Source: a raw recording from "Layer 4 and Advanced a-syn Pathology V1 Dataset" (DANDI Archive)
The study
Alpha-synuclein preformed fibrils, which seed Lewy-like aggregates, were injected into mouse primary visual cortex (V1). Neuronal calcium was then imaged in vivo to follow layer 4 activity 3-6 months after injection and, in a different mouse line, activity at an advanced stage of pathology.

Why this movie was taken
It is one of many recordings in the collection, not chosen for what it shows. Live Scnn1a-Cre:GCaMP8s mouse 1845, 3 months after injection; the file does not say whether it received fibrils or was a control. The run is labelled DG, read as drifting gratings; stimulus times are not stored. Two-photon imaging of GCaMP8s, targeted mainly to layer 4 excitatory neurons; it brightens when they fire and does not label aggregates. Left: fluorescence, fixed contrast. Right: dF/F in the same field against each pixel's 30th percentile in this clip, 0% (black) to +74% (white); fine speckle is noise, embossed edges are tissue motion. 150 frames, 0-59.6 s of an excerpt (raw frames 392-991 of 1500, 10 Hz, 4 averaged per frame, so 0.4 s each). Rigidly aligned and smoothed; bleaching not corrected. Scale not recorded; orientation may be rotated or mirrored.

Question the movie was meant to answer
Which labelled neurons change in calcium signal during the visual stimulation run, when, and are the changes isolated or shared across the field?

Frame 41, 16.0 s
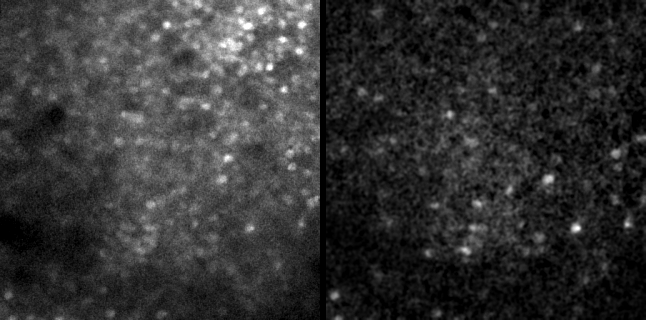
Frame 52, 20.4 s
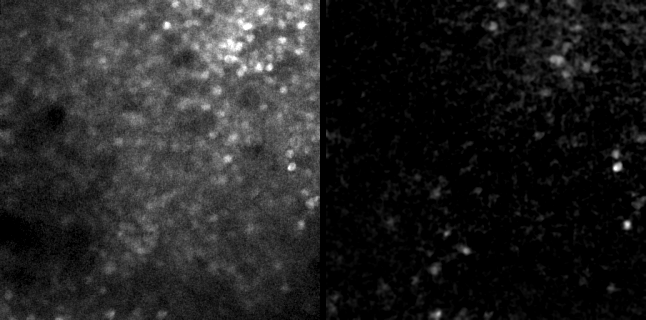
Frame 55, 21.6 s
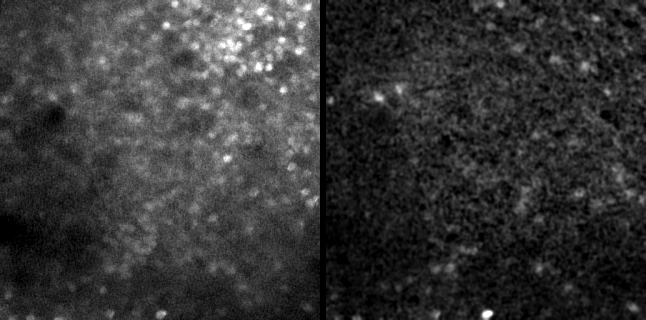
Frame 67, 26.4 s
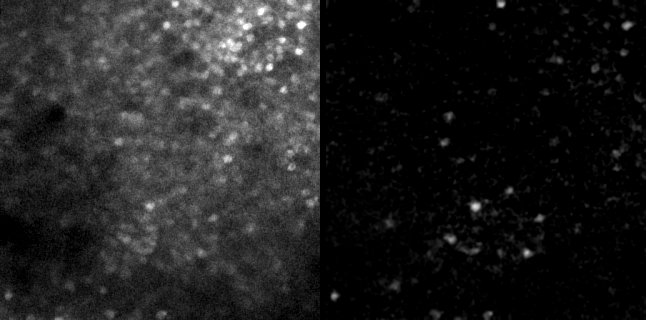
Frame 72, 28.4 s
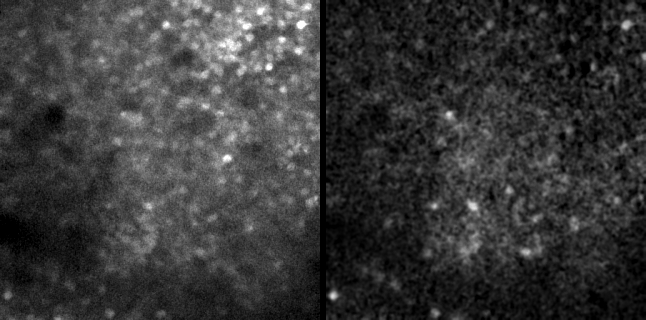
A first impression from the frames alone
Nearly the same constellation of cells remains above baseline in two deep troughs 12 s apart. Seen: when the background is almost black at 15.2 s and again at 27.2 s, faint cell-sized spots remain at many of the same positions, including the persistent central neuron and members of the lower group. Inference: this could be a tonically firing ensemble that outlasts the shared input. It could also come from the analysis: if these cells are in focus for well under 70% of the clip, their own 30th percentile is an out-of-focus value, and they look raised whenever in focus. That would also help explain why so few cells stand out later.

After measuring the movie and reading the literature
Repeated glow in dim moments reflects baseline choice
Some of the same nerve cells look lit in two dark moments 12 seconds apart, but of 11 that sit above the whole-clip baseline both times only 4 still do against the level of the first half-minute, so most of the pattern comes from how the baseline was set, probably because the tissue later shifted in depth.

What could not be tested comes first. There is no z-stack, inert marker or stimulus timing, so a depth change is inferred. A rebuilt movie containing only a linear plane effect recovered 3 of the 11 persistent spots. The cause is therefore less certain than the baseline effect.

The reader saw faint cells at similar places in two almost black frames, 15.2 and 27.2 s. They are there: 10 of 26 spots match, against 4.4 expected. That is not "nearly the same constellation". Nor are troughs special. Frame 39 shares as much with the first half-minute generally, and almost nothing with frames after 33 s; the deepest well-separated troughs share 0 of 25.

Baseline choice accounts for most of it. Of 13 shared cells, 11 are above the whole-clip 30th percentile at both troughs. Against the early epoch's own 30th percentile, 4 are. Six go from above at both troughs to below at both, including the central neuron; overlap no longer exceeds that of random cells (14 against 13.8), though it still exceeds shifted patterns.

Why is the baseline low? Tissue texture moves from an early to a late state, visiting the late side at 18-24 s. Disjoint half-fields and dark non-cell pixels follow the same course. An axis fitted without the 18-38 s frames recovers that excursion and the return, and predicts five of the cells there (R2 0.27-0.56), all five also tracking it at the fast scale. Depth change or tilt is the likeliest cause for those five. Seven of 13 cells are not predicted on held-out frames (R2 0.02 or less), and two of these, (24,166) and (158,226), have low whole-clip baselines all the same; real loss of activity may contribute there.

Four upper-right cells remain above the early baseline at both troughs. Two, (67,269) and (89,283), show clear transients in both halves: ordinary activity, and evidence that the test can detect a raised cell.

In five of five other movies, trough pairs shared no more cells than other pairs to within 0.03, while overlap correlated with background similarity. The per-cell baseline test was not run there.

Processing could have produced this: the baseline is taken over a 60 s excerpt, negative values are clipped to black, and averaging four frames hides fast decay. The nearest paper opened, PMC7318612, describes axial-motion artefacts in V1, mainly for boutons, and says somata are less affected. Nothing biological is left as new. The baseline reading is right for most shared cells; a tonic ensemble is not supported, although steady firing through the whole early epoch is not excluded.

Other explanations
Tonically firing ensemble that outlasts shared input (about 0.05). For: overlap exceeds chance. Against: only 4 of 13 remain above the early baseline at both troughs; overlap is no higher for trough pairs; the deepest pair shares 0 of 25. Steady firing through the whole early epoch would also rank low in that epoch, so this test does not exclude it.

Ordinary activity in a minority (about 0.9 for at least two). For: (67,269) and (89,283) stay well above the early baseline and show transients in both halves. (39,301) and (124,310) also stay above it, by a few raw units at frame 39. Does not explain most central and lower cells.

Real early-to-late fall in activity (about 0.2 as main cause across the shared cells; likelier for (24,166) and (158,226)). For: plane fails held-out prediction in 7 of 13 cells and the z-only movie is insufficient. Against as main cause: non-cell texture and disjoint half-fields share the course, and structures appear as well as fade. Dark texture may retain some cellular activity or scattered light.

Bleaching (under 0.05). For: mean brightness falls slightly. Against: several cells recover at 24-31 s after dimming.

Noise or display floor only (under 0.05). Against: overlap beats both nulls.

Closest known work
Nearest: PMC7318612 (passages opened). Axial motion in mouse V1 two-photon imaging changes intensity and distorts apparent activity; blood vessels serve as a z marker. Same: plane change mimicking activity in V1. Differs: synaptic boutons and a reference volume; it states that ~10 um somata change relatively little over a few microns, which counts against a small shift here. Left as new: nothing biological, only this instance in this rendering.

PMC8643497 (passages opened): alpha-synuclein mouse cortex; slow fluctuations removed with a sliding 8th percentile before F0. Same: disease setting, somatic calcium. Differs: mRuby2-based registration and a sliding baseline, which would reduce this artefact.

PMC9518861 (search abstract only): separates motion artefacts with a second inert channel, absent here.

PMC9142688 (search abstract only): slow non-uniform in-plane distortion, not baseline.

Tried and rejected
Rigid or block registration: remaining block shifts were mostly under 1 px, and mean frame correlation rose only from 0.908 to 0.920.
Rolling 15 s baseline: 18 overlaps remained, not decisive because the detector uses local contrast.
Linear plane regression: central and lower cells became unremarkable (ranks 0.41-0.83), while (67,269) stayed at 0.97 and 0.95.
Linear plane effect as a full account: rejected; 3 of 11 spots reproduced.
In-sample R2 of 0.66-0.89 for four cells fell to 0.33-0.56 on held-out frames, so the held-out values are preferred.
Late-epoch baseline: 38 overlaps, in the predicted direction, but with more spots overall.
A temporal-skew map was computed in a check and not used.

